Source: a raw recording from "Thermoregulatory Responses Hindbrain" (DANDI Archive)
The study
The authors image hindbrain neurons of larval zebrafish by two-photon microscopy, one plane after another, while a heating laser drives a slow, random temperature stimulus and the tail is tracked. They ask how hindbrain activity relates to temperature and thermoregulatory behaviour.

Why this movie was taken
It is one plane (10 of 30, 5 µm steps) from one of many fish, collected to survey activity across the hindbrain; it was not chosen for what it shows and may be uneventful. Fish34, 6 days old, mitfa -/- (pigment-deficient), ventral hindbrain. Single grey panel: elavl3-H2B:GCaMP6s in neuronal nuclei, seen as round spots that brighten as calcium rises; the vglut2a-mCherry channel is not shown. 197 frames, 0 to 493.3 s, about 2.5 s apart, each averaging 6 raw frames, so fast changes are blurred. Pixels 1 µm; light smoothing, fixed contrast, gamma 0.8; no motion or bleaching correction added; orientation may be rotated or mirrored. Temperature is 22.2 °C at 0 s, 24.7 at 10 s, then fluctuates at about 24-27.5 °C (sampled highs 27.3 at 230 s and 27.4 at 320 s; low 24.1 at 360 s). Tail movements, outside the image: 14-16, 93, 163, 202-205, 228, 301, 307-308, 387, 479 s; small ones may be missed.

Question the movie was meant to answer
Does the brightness of hindbrain nuclei change during the recording, where and when, and does any change relate to temperature or tail movements?

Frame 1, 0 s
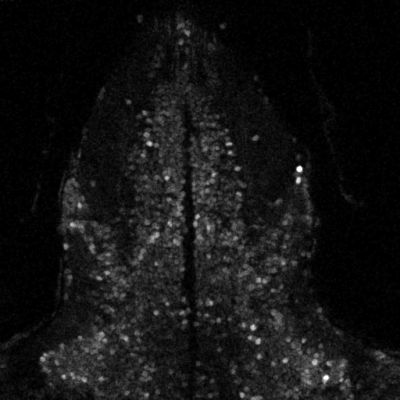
The hindbrain of a six-day zebrafish larva holds densely packed neurons on either side of the midline, the dark cleft dividing this plane. Its narrowing end is probably the caudal hindbrain approaching the spinal cord, though orientation is not certain. There, cell bodies form columns beside the midline, and the darker flanks are probably neuropil, where axons and dendrites meet and contain few labelled nuclei.

From other work, hindbrain circuits receive heat information relayed from sensory neurons of the trigeminal ganglia, integrate it, and drive reticulospinal neurons that command swims and turns. A larva cannot heat itself, so it regulates temperature by moving. Here the laser will vary temperature while H2B-GCaMP6s reports calcium entering nuclei after firing. That signal rises and falls over seconds, so it should follow slow temperature coding better than individual spikes.

At 22.2 °C, just before warming and before the first detected tail movement, most nuclei are dim, with scattered bright ones in both halves, including a striking pair at one lateral edge and a group in the broad end. These may be active neurons, or cells with high indicator expression or resting calcium. One frame cannot separate these, so it serves as the baseline.

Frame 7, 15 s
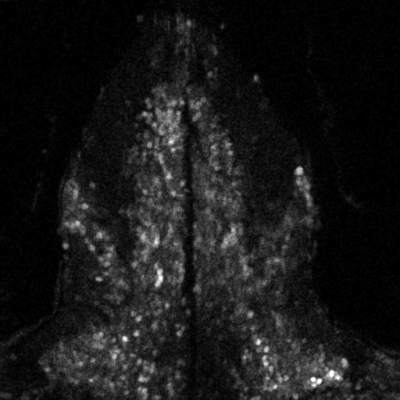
A small cluster of neurons at one lateral corner of the broad end becomes active almost as soon as warming begins. One nucleus was bright at baseline; several more brighten by 3 s, the group is brighter still by 5-8 s, and it remains bright to 13 s, with a much weaker counterpart on the other side. This timing fits sustained heat-driven input, but a single warming step cannot exclude spontaneous firing or a response to the start of scanning. The lateral-edge pair stays steady through 13 s, so its brightness shows no clear dependence on this warming.

At 15 s, during the first tail movement, the medial columns look brighter, most clearly near the narrow end and more on one side. Motor-related neurons were probably recruited, but movement also smeared nuclei into streaks and may have shifted other cells into the plane. Only brightening that outlasts the movement could be attributed confidently to calcium.

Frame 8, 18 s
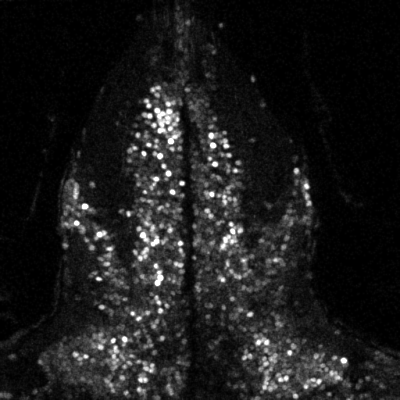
Neurons across much of the hindbrain carry raised calcium just after the first tail movement. More than a third of the measurable nuclei are brighter than before the swim, and most are sharp again, so calcium probably rose in many cells, which supports the motor-related recruitment suggested at 15 s. The tissue also sits about 2 µm from its pre-swim position, so a depth change could have brought in some different cells. Slow nuclear GCaMP6s would also make the signal outlast the firing itself.

Recruitment is patchy: a dense medial group near the narrow end lights up on one side, while a sparser row responds along the outer part of the opposite column. Further scattered cells brighten beside the midline and laterally. Such breadth probably combines motor command, sensory feedback from the moving tail and arousal; the asymmetry could reflect a turn or merely a tilted plane.

Two groups part from this wave. The early-warming corner cluster is no brighter, and several of its nuclei look dimmer. The lateral-edge pair is fading while nuclei right beside it brighten, which may mean the swim silences a tonically active pair. Because the movement came during warming, one event cannot separate heat from motor activity.

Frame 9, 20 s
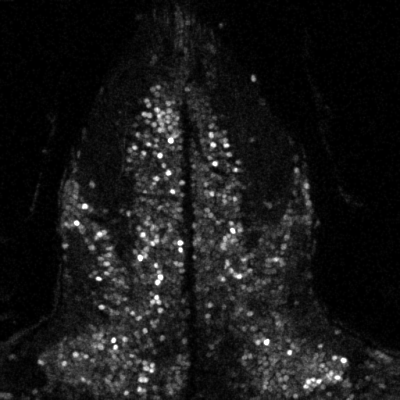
The post-swim calcium wave is already fading, so the swim probably drove a brief burst of firing in many of these neurons. The dense medial group near the narrow end dims most, while the row in the opposite column fades less. Several single nuclei among the dimming cells stay bright, and a few beside the midline and in the mid-hindbrain brighten further. These may belong to neurons that keep firing after the movement, or to cells whose calcium clears more slowly.

Most nuclei keep their positions as the columns lose about half of their excess signal in one 2.5 s frame, which favours falling calcium. Because the tissue moved during the swim, settling back in depth could still contribute.

Meanwhile, the lateral corner cluster in the broad end, apparently the one active early in warming, brightens again as the wave subsides. This strengthens its separation from the swim-linked cells. Renewed heat drive, release from movement-related suppression, or refocusing could each explain it. The lateral-edge pair does the opposite of the wave's recruited cells: both members keep fading although their outlines remain in place, as expected if their tonic firing stopped with the swim and calcium is clearing.

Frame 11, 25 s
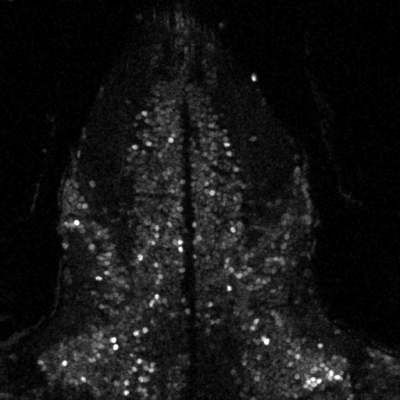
The hindbrain is returning to a quieter state after the swim, with little sign that most recruited neurons keep firing. The dense medial group near the narrow end fades through 23 s and merges into its dim neighbours by 25 s, while the opposite row keeps only a few bright outer cells. The column signal falls stepwise, to about a fifth of its peak 5 s after it and under a tenth at 7-8 s, which fits calcium clearance better than one abrupt refocusing. A small depth shift may still contribute, because the tissue is still drifting back after the movement.

Two adjacent neurons beside the midline remain bright, although they were dim before the swim, so they are clearing slowly or still firing. A near-mirror pair of sites in the broad end, one on each side, also stays bright. Both members of the lateral-edge pair are now dim, well after the movement ended, which suggests suppression that outlasts the swim rather than a moment of blur.

The lateral corner cluster stays bright as the swim-linked cells fade, although its outermost bright nucleus dims. Its separate time course suggests a different input; sustained warmth is a candidate, but spontaneous activity remains possible.

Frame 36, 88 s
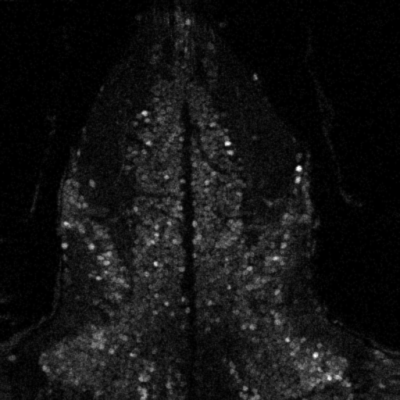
The hindbrain settles into sparse, low activity over a minute with no detected tail movement, so the broad post-swim calcium does not persist. Most bright cells beside the midline and in the broad end fade by 35-45 s; one of the two adjacent midline neurons is still bright at 35 s, then dims too. A few outer cells of the medial columns stay bright on both sides, from tonic firing or high indicator expression, and one outer cell flares alone at 40-43 s.

The lateral corner cluster fires in recurrent bursts: it is dim at 35 s, flares at 40 s, again at 53-58 s along with a nucleus closer to the midline, again at 70 s, and at 81-86 s, with lulls between. Swimming is therefore not needed to drive it. Temperature falls from 26.8 °C at 30 s to about 25 °C by 60 s and stays near 25 °C to 80 s, so these bursts come during cooling or steady temperature; intrinsic bursting or another input fits better than simple heat drive.

The lateral-edge pair starts to recover at 28-30 s and is bright again by about 38 s. A slow return in place over more than 10 s fits tonic firing resuming after a swim-linked pause better than tissue snapping back.

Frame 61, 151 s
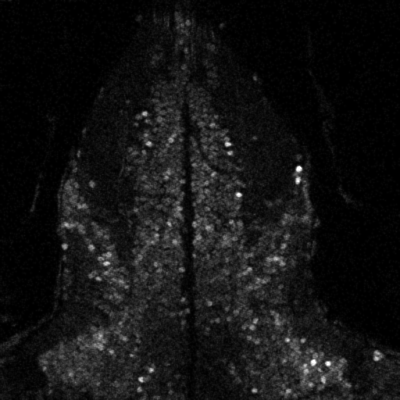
The second swim, at 93 s, recruits far fewer neurons than the first: about one nucleus in eight brightens, against more than a third then. The response peaks at 96 s, mainly in one medial column near the narrow end, with a few cells elsewhere, and most have faded by about 103-108 s. The near-mirror broad-end sites that outlasted the first swim light on both sides again and persist past 100 s. Swims therefore engage a shared set of cells to very different degrees, perhaps with bout vigour or arousal. One near-midline neuron from this set brightens again near 131 s without a detected swim, so it is not strictly motor-locked.

The lateral corner cluster does not follow the swim either. It is subdued from about 91 to 113 s, which are among the warmest samples so far (26.2-26.6 °C), then bursts near 121, 136 and 148-151 s, with partly different members, as temperature varies between about 25.3 and 26.5 °C. Simple heat drive is therefore unlikely, and recurrent intrinsic or other input fits better.

The lateral-edge pair again dims after a swim, to roughly half, and recovers by 103-108 s. The weaker dip after a weaker wave fits suppression tied to the swim signal.

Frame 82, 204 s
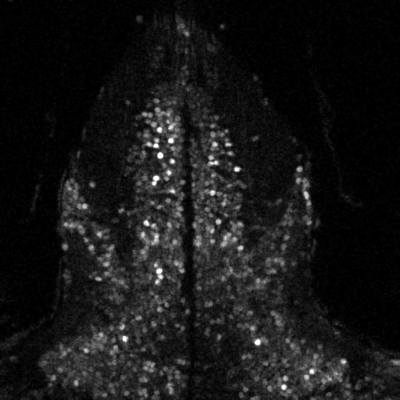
The swim at 202-205 s, still in progress at 204 s, recruits neurons across the hindbrain in a pattern resembling the first wave. The dense medial group near the narrow end fires strongly on one side, with a sparser outer row opposite. The brief 163 s swim had already set off a wave of middling size: at 164-166 s about a fifth of nuclei brightened in both medial columns and the broad end, then faded by 171-174 s. Recruitment is thus graded; bout length or vigour may set it, and similar turns could explain the asymmetry.

Cells recruited by the 163 s swim ended at different times. The two adjacent near-midline neurons that stayed bright after the first swim peaked at 166-169 s and dimmed by 176 s, while the near-mirror broad-end sites stayed bright for over 10 s. The same dim nuclei in the medial broad end now brighten again in place, so this is probably recruitment rather than a new plane.

The corner cluster flickered throughout, with a flare at 201 s just before the detected swim, then weakened as the wave rose. Temperature was almost flat (25.1-25.9 °C), so neither the flickering nor this wave needs a large heat change. The lateral-edge pair had dipped slightly at 164-166 s and is dimming again.

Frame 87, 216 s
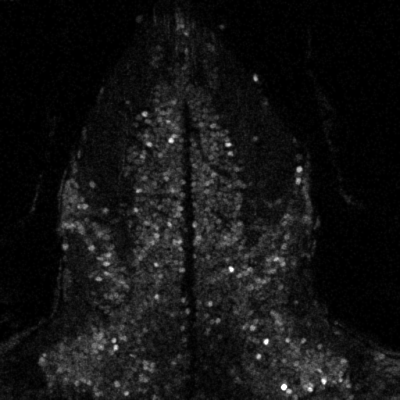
Calcium across the hindbrain peaks just after the 202-205 s bout ends, then clears over about 10 s. At 206 s the medial columns on both sides are at their brightest, along with some lateral neurons. Recruitment is therefore more bilateral than I inferred at 204 s, which weakens the turn explanation. A peak that slightly outlasts movement fits slow nuclear GCaMP6s integrating a burst of motor commands, tail feedback or arousal. Nuclei fade in place, losing nearly half of the excess signal in each 2.5 s frame, with the tissue displaced by less than 0.5 µm, as calcium clearance would produce. Elsewhere, a medial stripe of glycinergic hindbrain neurons is closely locked to swimming (PMC6134141), and some of these cells could be of that kind.

Some neurons decay on their own schedule. One cell in the dense medial group stays bright to 214 s. A neuron in the opposite column, nearer the broad end, lights by 206 s and persists, and a lone cell at the hindbrain's lateral margin switches on at 209 s and stays bright. Several corner-cluster cells also outlast the wave, at a nearly constant 25.5 °C.

The lateral-edge pair behaves inversely: it fades as its neighbours flare, bottoms out at 209-211 s and recovers smoothly from 213 to 218 s. With its nuclei still visible in place, suppression of tonic firing is the likelier cause.

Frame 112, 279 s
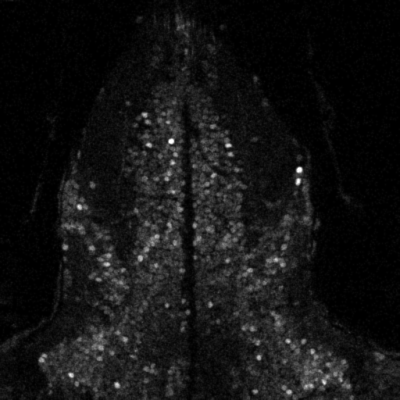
The 228 s swim sets off a wave of middling size, after which a selected set of neurons stays active. Calcium rises at 229 s and peaks at 232 s in about a fifth of the nuclei, most of all in the dense medial group near the narrow end, with fewer cells in the opposite column. By 237 s most have faded, leaving a near-midline cell near the narrow end, the lone cell in the opposite column and broad-end cells on both sides, including an adjacent pair. Many are the same cells that outlasted the previous wave, so they probably share an input or slow clearance. Temperature climbs from 25.6 to 27.3 °C between 220 and 230 s, so movement and warming cannot be separated here; warming may even have helped trigger the swim.

Most of this set fades by 247 s, but the near-midline cell flares again at 279 s without a detected swim, so movement is not its only drive. The lateral corner cluster is active near 229 and 237 s, subdued at 247 s and active again at 259 s as temperature falls, fitting recurrent bursts. Meanwhile one outer column cell fires near 259 s and fades, while a short oblique row opposite slowly brightens. The lateral-edge pair dips briefly at 232 s and is bright again by 237 s, a shallow suppression that matches the modest wave.

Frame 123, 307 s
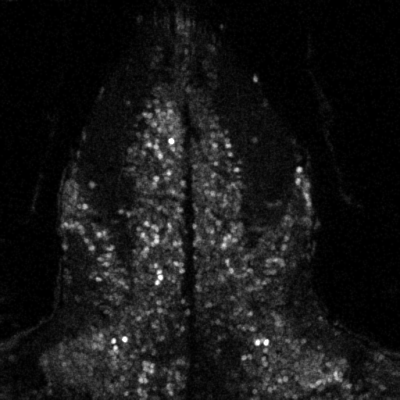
Two bouts of tail movement recruit the hindbrain in steps, after a separate one-sided episode. Around 289 s, with no detected swim, mid-hindbrain neurons brighten in the column opposite the dense medial group, then fade by 297 s. Their side-specific activity might reflect a missed small movement or an internally generated turning bias; in other work, hindbrain populations in rhombomeres 2-3 alternate between sides and bias turns (PMC4841782).

Just after the 301 s swim, a tight group lights in the other column and the near-midline cell rekindles after fading. As the second bout begins at 307 s, the dense medial group joins, and small groups at near-mirror positions in the broad end, the sites that outlasted earlier swims, become intensely bright. This repeats the broad swim wave and fits calcium summing over successive motor bursts, although movement still confounds some changes.

The lateral corner cluster instead peaks at 292-297 s and weakens through the swims, reinforcing its separate timing. Temperature rises from 25.6 °C at 290 s to 26.2 °C at 300 s and 27.0 °C at 310 s, so the cluster declines while warming continues, which argues against simple heat drive. The lateral-edge pair dims partly after the 301 s swim.

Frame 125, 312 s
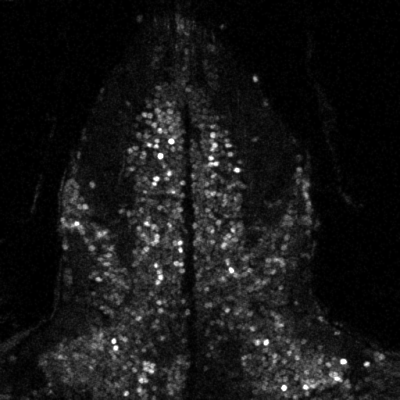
Hindbrain recruitment peaks at 310 s, just after the second bout, then is already subsiding at 312 s. Both medial columns light up together at the peak, repeating the bilateral pattern of the 202-205 s bout and fitting motor commands, tail feedback or arousal summed by slow nuclear GCaMP6s. The dense medial group and the mid-hindbrain cells then lose about half of their excess signal within one frame. Earlier waves fell at the same pace and the tissue barely moves sideways here, so calcium clearance after a brief burst can account for most of the drop.

Individual neurons diverge as the wave fades. The near-midline cell and a bright neighbour stay active, while a few neurons in the opposite column and two cells beside the midline brighten by 312 s; these two also lit late after the first swim and the 163 s swim. In the broad end, the near-mirror groups weaken unevenly.

The lateral corner cluster rises as the swim wave declines, joined by a bright cell beyond its outer edge. Its rebound again suggests separate drive. Temperature reaches 27.0 °C at 310 s and 27.4 °C at 320 s, so warming is a candidate, but post-swim release would also fit. The lateral-edge pair fades again after the swim, with its neighbours bright, as a suppressed pair would.

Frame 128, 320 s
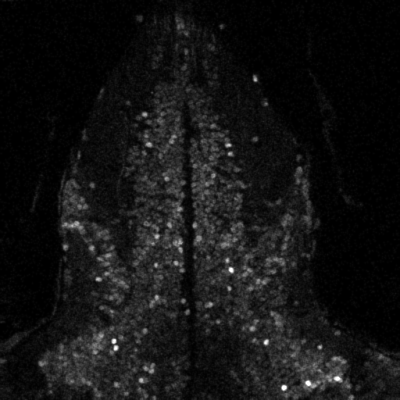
Calcium clears from most swim-recruited neurons between 312 and 320 s, although the larva is at 27.4 °C, the warmest sampled moment, by the end. Warmth alone therefore does not sustain the broad wave, which fits a transient motor or arousal burst better. Both medial columns fade progressively and in place, as calcium clearance would produce.

The cells that outlasted the peak switch off at different times. The near-midline cell and its neighbour stay bright to 315 s, then fade; the two cells bordering the midline hold to 317 s before dimming. One mid-hindbrain neuron opposite and an adjacent broad-end pair remain bright. They were far dimmer before these swims, so the signal is recent recruitment, through continued firing or slow clearance rather than high resting signal. The lateral-edge pair reaches its lowest point at 314-317 s, its silence outlasting the broad wave.

The lateral corner cluster loses several bright members while a few persist, so its rebound does not grow into a group response at this warm moment. This weakens simple heat drive, but slow nuclear calcium and temperature sampled only every 10 s leave delayed or rate-sensitive coding possible.

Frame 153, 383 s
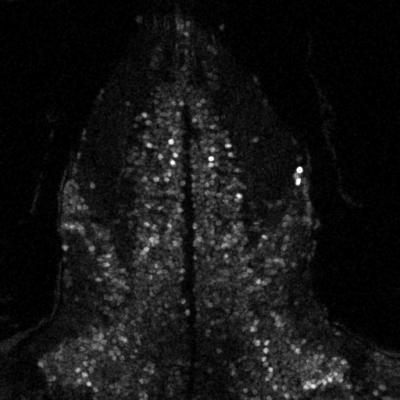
Once the swim wave clears, the hindbrain is quiet through about a minute without detected movement, and small sets of neurons fire at separate times. By 330 s a file of cells beside the midline near the narrow end lights in one column, then fades by 340 s. One outer neuron opposite is bright through 352-362 s as temperature falls to 24.1 °C at 360 s. Cooling could drive it, but the same cell also fired at 40 and 179 s near 25-26 °C, which makes spontaneous firing more likely.

By 383 s, 4 s before the next detected swim, near-midline cells fire on both sides, including some of those active at 330 s, and cells in the column opposite the dense group have been brighter since 375 s. This may be premotor build-up or an undetected small movement, though the 330 s burst shows that such firing need not end in a detected swim.

The lateral corner cluster is active at 352 s, strongest at 367-370 s and still active at 378-383 s, close to the coolest samples (24.1-25.0 °C), further weakening simple heat drive. The lateral-edge pair returns between 322 and 330 s and stays bright despite the cooling, so its brightness follows swims rather than temperature.

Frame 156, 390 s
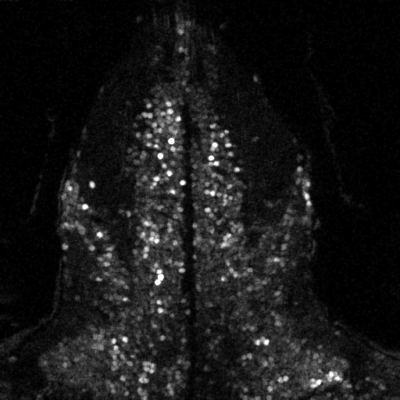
The 387 s swim recruits the hindbrain broadly again. Calcium starts rising by 388 s and is much higher at 390 s, a delay that fits slow nuclear GCaMP6s integrating motor commands, tail feedback or arousal. The dense medial group near the narrow end responds most, with a sparser set in the opposite column, a tight mid-hindbrain trio and several lateral neurons. About a quarter of nuclei brighten, fewer than after the strongest waves, which shows that a broad wave does not require a long detected bout. The swim falls within a steep warming, from 24.9 °C at 380 s to 26.9 °C at 390 s, so rising heat may have helped trigger it.

The premotor build-up proposed at 383 s gains little support: near-midline cells on the dense-group side dim by 385 s, while an adjacent pair opposite holds or brightens slightly.

The lateral corner cluster instead brightens at 385 s, before the detected swim, and weakens slightly by 390 s, again out of step with the wave. The lateral-edge pair stays bright through 388 s, then fades in place as its neighbouring edge nuclei flare. This opposite response in touching cells fits swim-linked suppression of the pair better than tissue displacement.

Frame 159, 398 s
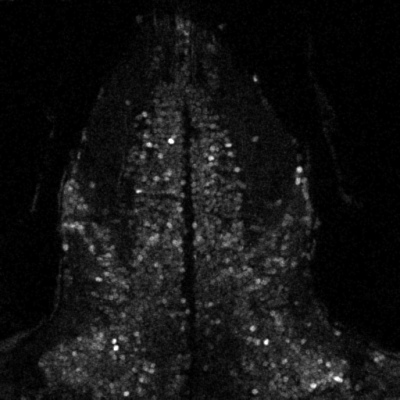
The swim-linked activity collapses within about 5 s, so the 387 s swim probably triggered only a brief burst. Most of the fall comes between 390 and 393 s: the dense medial group, the mid-hindbrain trio and several lateral neurons all dim together. The columns lose about half of their excess signal per frame, the pace seen after other waves, so calcium clearance after firing stops is a sufficient explanation. The lateral-edge pair reaches its low point at 393 s, lagging the wave, and is partly bright again by 398 s, as expected if its firing paused and then resumed. This shorter pause follows a weaker wave.

Several neurons do not follow the fall. The near-midline cell stays bright throughout, again outlasting its neighbours, and so do the near-mirror broad-end sites, while a few cells opposite brighten or hold at 393 s before fading. A cell on the outer edge of the dense-group column brightens progressively from 393 to 398 s, perhaps from delayed firing or movement into the plane.

The lateral corner cluster thins to a few bright members, with no rebound comparable to that at 312 s, so post-swim release does not reliably drive it. It fades although temperature holds at 26.9 °C from 390 to 400 s, which again speaks against simple heat drive.

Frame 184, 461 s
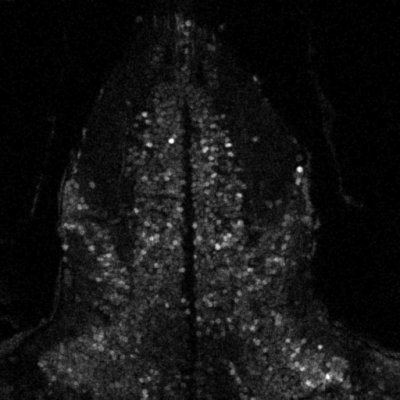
With no tail movement detected, the hindbrain keeps generating small one-sided bursts. At 408 s a mid-hindbrain cluster fires in the column opposite the dense medial group; by 413-418 s it is quiet. The other column is active twice, near 425 and 440 s, with an oblique row and a file near the midline. This fades by 451 s as a single nearby neuron flares, and at 461 s the first cluster is active again. In other work, mutually inhibiting hindbrain populations alternate slowly and bias turn direction (PMC4841782), at a pace that depends on water temperature (PMC10171858). Here the order looks like switching, but between swims across the recording so far the cluster and the oblique row are not reliably opposed, and larger parts of the two columns tend to rise together, so independent bursts explain it equally well.

The lateral corner cluster is active at 408 and 461 s, with its same-side mid-hindbrain cluster, as also near 289 s, while its counterparts stand out intermittently at 418-445 s. Temperature falls from 26.7 °C at 410 s to 24.9 °C at 440 s and recovers to 25.9 °C at 460 s, so these bursts do not simply follow warmth. The near-midline cell flares at 461 s on the dense-group side. Medial broad-end nuclei light with the mid-hindbrain cluster at 408 and 461 s while the surrounding dim tissue stays unchanged, so they were probably co-active rather than shifted into view.

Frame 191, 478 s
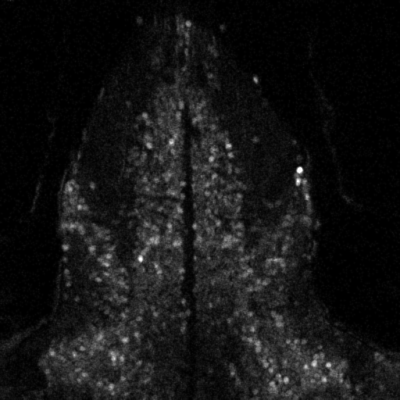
Activity changes hands between small groups before the 479 s swim, but not as a clean side switch. The mid-hindbrain cluster opposite the dense medial group fades by 466-468 s while the oblique row on the dense-group side brightens at 468 s, as a side-switching circuit would predict. Yet two neighbouring neurons near the cluster's midline edge, closer to the narrow end, light at 468-473 s, and the corner cluster, dimmer at 468 s when cells in its counterpart light, is strong again at 471-473 s. This weakens the idea that they share one alternating drive. One outer-column neuron flares alone at 463 s and fades over about 10 s, consistent with a brief burst cleared slowly; the same cell has flared alone several times before.

No broad wave precedes the swim. At 478 s one mid-hindbrain neuron on the dense-group side abruptly brightens, but nuclei blur across the columns and the tissue starts to shift, so swim onset may already be displacing it. Medial broad-end nuclei that lit with the mid-hindbrain cluster have faded with it by 468 s. The lateral-edge pair stays bright, as it does between swims. Temperature eases from 26.5 °C at 470 s to 25.9 °C at 480 s, so this swim, unlike the one at 387 s, does not accompany steep warming.

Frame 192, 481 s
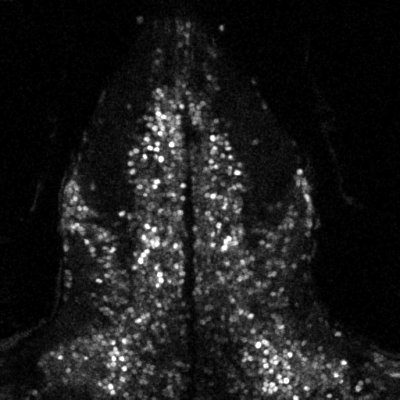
The 479 s swim sets off another broad hindbrain wave: within about 2 s, many nuclei in both medial columns carry far more calcium. About two nuclei in five brighten, one of the two largest waves of the recording, although the detected movement is brief, so detected bout length does not set recruitment. The dense medial group lights strongly with a sparser outer row opposite, as in earlier waves, so these cells probably receive a repeatable motor command, tail feedback or arousal signal. The mid-hindbrain also responds on both sides, and near-mirror groups brighten in the broad end, as they did at 307 s, so the wave is not confined to one turning side.

The neuron that brightened at 478 s is still bright and now ends a lit oblique row, so it was probably an early recruit rather than only displaced tissue.

The lateral corner cluster again parts from the wave: members bright at 473 s had faded by 478 s and most stay dim while cells medial to it light. The lateral-edge pair begins to dim as nearby edge nuclei flare, its usual response to a swim. The tissue moves about 2-3 µm at this swim, more than at most others, so displacement probably exaggerates some recruitment. At about 26 °C and slightly cooling, the larva was not being strongly heated, so warming is not needed for a large wave.

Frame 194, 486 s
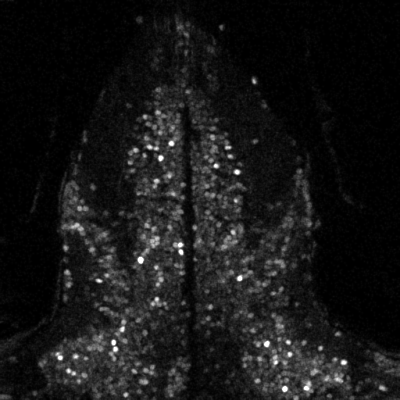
The 479 s swim wave is subsiding, so the motor command, tail feedback or arousal behind it was probably brief. The dense medial group, the mid-hindbrain cells and the near-mirror broad-end groups dim by 483 s and further by 486 s, although a few broad-end cells hold. This stepwise fall, largely in place and at much the pace of earlier waves, fits slow nuclear calcium clearance; the tissue is still about 2 µm from its pre-swim position, so some cells may differ.

Several neurons follow their own schedule. The end cell of the oblique row stays bright as the rest of its row fades, and the near-midline cell again outlasts its neighbours. Two cells bordering the midline light in sequence, one by 483 s and both strongly by 486 s. They are the delayed pair of 312 s, also lit after the first swim and the 163 s swim; they may carry a post-swim signal. A lone neuron opposite lights at 483 s and persists.

Several cells of the corner cluster brighten modestly at 486 s as the wave declines, and so do several in its counterpart, a rebound like that at 312 s but weaker. The lateral-edge pair does not recover: both members keep dimming through 486 s with outlines in place, as after the other strong waves.

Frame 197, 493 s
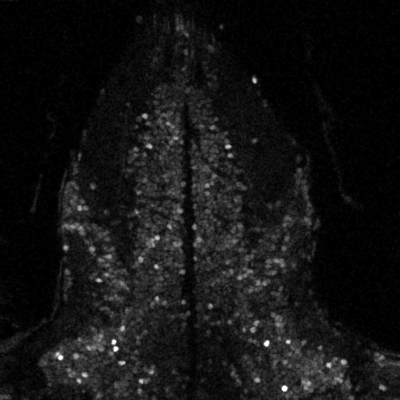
The hindbrain ends the recording in a low-activity state: the 479 s swim wave has cleared within about 14 s. The dense medial group and its sparser counterpart have mostly cleared by 488 s, and the near-midline cell fades by 491 s. The oblique row's end cell and the two midline-bordering cells fade more gradually, fitting slow nuclear calcium clearance after firing stops. Some corner-cluster members peak modestly at 486-488 s, then dim.

Some neurons are still in a post-swim state. The near-mirror broad-end cells remain bright on both sides at 493 s; they were dim before the swim, so this is lasting activity or slow clearance. The lateral-edge pair is still dim at the end, having shone between almost all earlier swims, and the tissue remains about 1 µm from its pre-swim position.

Across the recording, the clearest repeatable relation is to swimming: every detected swim is followed by a rise in overlapping sets of neurons, small after 93 and 301 s, large after 14-16, 202-205, 307 and 479 s, while the lateral-edge pair dims. Smaller groups fire without detected swims. No convincing heat-coding group emerges from the 10 s temperature samples, though most swims came while temperature was rising.

